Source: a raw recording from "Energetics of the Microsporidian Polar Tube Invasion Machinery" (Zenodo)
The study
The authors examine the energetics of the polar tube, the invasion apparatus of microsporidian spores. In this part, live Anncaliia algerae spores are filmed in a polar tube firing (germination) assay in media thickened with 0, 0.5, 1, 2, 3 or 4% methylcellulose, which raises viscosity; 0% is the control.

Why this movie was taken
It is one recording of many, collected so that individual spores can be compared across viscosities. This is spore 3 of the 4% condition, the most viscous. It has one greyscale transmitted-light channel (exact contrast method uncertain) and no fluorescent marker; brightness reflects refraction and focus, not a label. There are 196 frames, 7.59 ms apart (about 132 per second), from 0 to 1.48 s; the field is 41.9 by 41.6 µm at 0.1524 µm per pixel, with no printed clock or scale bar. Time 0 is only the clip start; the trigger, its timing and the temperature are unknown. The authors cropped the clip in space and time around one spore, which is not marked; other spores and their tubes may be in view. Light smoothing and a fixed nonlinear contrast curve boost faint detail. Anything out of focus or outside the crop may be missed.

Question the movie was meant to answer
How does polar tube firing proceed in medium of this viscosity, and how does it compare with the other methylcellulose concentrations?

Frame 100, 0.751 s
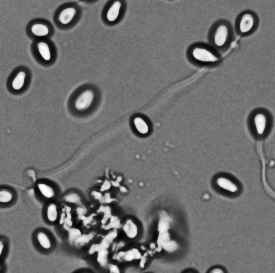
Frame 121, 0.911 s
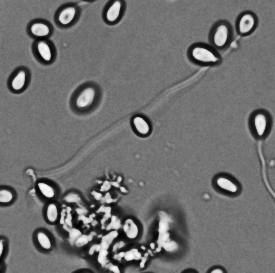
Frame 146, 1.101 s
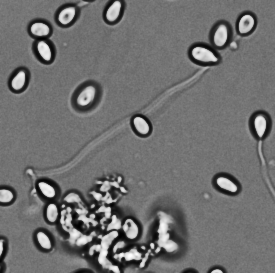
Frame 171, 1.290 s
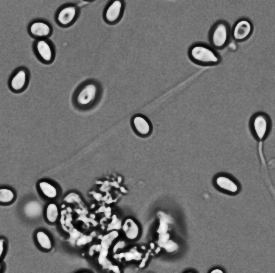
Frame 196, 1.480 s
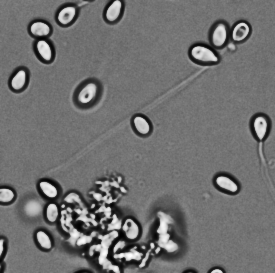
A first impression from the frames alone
Tube contrast collapses as a wave running away from the parent, faster than the tube itself fired. The tube keeps strong contrast from firing until 1.138 s and is faint by 1.184 s. The notes time the loss as starting near the parent at about 1.13 s and reaching the hook, about 25 µm away, about 25 ms later. That is roughly 1 mm/s, against about 350 µm/s for the fastest tube advance. Neighbouring spores stay sharp, and the parent empties at the same time. I infer that the trailing end of the cargo runs through the finished tube. If so, cargo moves faster than the tube everts even at 4% methylcellulose, as could happen if the medium outside drags little on flow inside the tube. Only about three frames record the wave.

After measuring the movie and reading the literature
Fired tubes fade from the spore end outward
As the contents of a microsporidian spore come out of its fired tube, the tube quickly turns faint; in 3 of 3 tubes measured in the thickest medium, but in neither of 2 in thinner medium, the fading clearly started at the spore end and ran outward.

First, what is missing or went against the idea. No cargo is labelled, so nothing here shows directly that the front is moving cargo. Neither of two tubes in 1% medium has a consistent spore-end-first order, and a 0% tube fades slowly, over about half a second.

A microsporidian spore fires a hollow tube and then pushes its living contents, the sporoplasm, through it. In this clip the tube fires at about 340-400 µm/s, stays high in contrast for most of a second, and fades within about ten frames.

The wave the first reader saw is real in this tube. The part near the parent dims about three frames before the far part, 19 µm away, giving roughly 0.8-1.2 mm/s, two to three times the firing speed. Simulated simultaneous dimming with the measured noise did not reproduce the slope in 1,000 trials at any level; a cruder null came close once in 4,000. Undoing much of the display curve does not remove it. Neighbouring spores and a second tube stay steady. The frames are single-plane and not averaged. Still, three frames carry the result, and the speed is not uniform along the tube.

A pale ball, the emerging sporoplasm, grows at the tip as the tube fades; this holds in all five tubes whose rapid collapse was filmed. The order holds in three of the five: the main tube, spore 5 (about 0.7 mm/s, clip cut short) and spore 8 (1.3-3.8 mm/s depending on the level), all at 4%. Firing was measured in two of these three, and the front was faster in both.

I think the tube narrows and loses content as the last sporoplasm leaves. Tubes holding cargo are known to be wider than those without, and the contrast left, about 0.4-0.5, suits that. Whether the front is the cargo's tail or a release of pressure letting an elastic tube narrow is open. The tube-wide part of the fading and the 1% tubes favour the second. The parent's visible change comes slightly after the near tube dims. The viscosity argument is untested; three tubes against two cannot carry it.

The source paper describes abrupt expulsion of nuclei and a buckling mechanism, but the passages I read do not mention such a front. The nearest measurement, up to 270 µm/s for nuclei, was made at 20 frames per second. What is left as new is the ordered, label-free fading in three 4% tubes. Labelled cytoplasm filmed at 1,000 frames per second would settle its cause.

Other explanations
1. Release of pressure or elastic narrowing of the wall, nearly tube-wide or starting at the spore end, while material still leaves at the tip. The front would be a deflation wave, not cargo. For: no order in the 1% tubes, level-dependent speed in spore 8, several-frame tail, straightening afterwards. Against: the sharp slanted edge in the main tube. About 40%; it overlaps with the leading view, since emptying and narrowing can happen together.
2. Change of focus as the tube moves. For: tubes are not flat and do straighten; the slow 0% fading, unequal along the tube, could be this. Against, for the main tube: steady bystanders and second tube, and matched fractions in bright- and dark-cored tubes. About 8%.
3. Noise, display curve or frame rate. Against: simultaneous-dimming null and contrast-curve test. About 1% for order in the main tube; the exact speed remains limited to about three frames.
4. The first reader's viscosity argument (little outside drag on internal flow). Not supported and not testable: order is seen only at 4%, from three tubes, against two at 1% and one unclear 0% tube. This difference could be chance, focus or curvature.

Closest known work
NEAREST: PMC7526891 (opened by passages). A. algerae nuclei travel at up to 270 ± 115 µm/s, described as comparable to firing, pause, and then leave; imaged at 20 frames/s. E. hellem tubes shorten after cargo leaves. Same: passage and expulsion after extension. Different: nuclei, not the rear of the column; no contrast front; about 4 times slower, at a frame rate that would under-resolve faster motion.
PMC10942582 (opened by passages): source paper; abrupt second-stage expulsion and buckling model; no front.
PMC10865828 (opened by passages): N. bombycis tubes wider with vesicles than without; static cryo-EM.
PMC10931468 (opened by passages): V. necatrix filled and empty tubes differ in width and wall; light kymographs at 15 frames/s; no front speed.
PMC10381864 (opened by passages): review; tube said to stretch from 100 to 600 nm during passage.
Seen only in searches: PMC7493173, PMC5413088, PMC10229552, PMC10468886.
LEFT AS NEW: a label-free, time-resolved, spore-end-first loss of tube contrast within tens of milliseconds, in three 4% tubes. That tubes are thinner once emptied is already known.

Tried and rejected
NEEDED BUT NOT POSSIBLE: labelled cargo, and filming at 1,000 frames/s, which alone could separate cargo from a deflation wave. Viscosity comparison: too few usable tubes.
RUN: simultaneous-dimming null for four tubes, partial undoing of the contrast curve, firing speeds, 0% near/middle/far contrast.
AGAINST THE READING: 1% tube 1 slightly reversed at all levels; 1% tube 2 reversed at 35%; spore 8 speed depends on level; sigmoid fits showed near-simultaneous dimming in other8 and other3.
FAILED: ball size as a flow estimate, saturated and defocused; earlier threshold firing speeds in other8 tube 2 and other3, replaced by 198, 264 and 169 µm/s for other8 tubes 1 and 2 and other3; firing in spore 5 not measured; one crashed script. My first submission called 1% tube 2 weakly ordered from its steepest-drop time (rho 0.32, p 0.21); that is withdrawn.
RAW DATA: single-plane frames with no projection or time averaging that I know of; spatial smoothing and the display curve act alike on all frames. Cropping in time cuts spore 5 and spore 4 short.

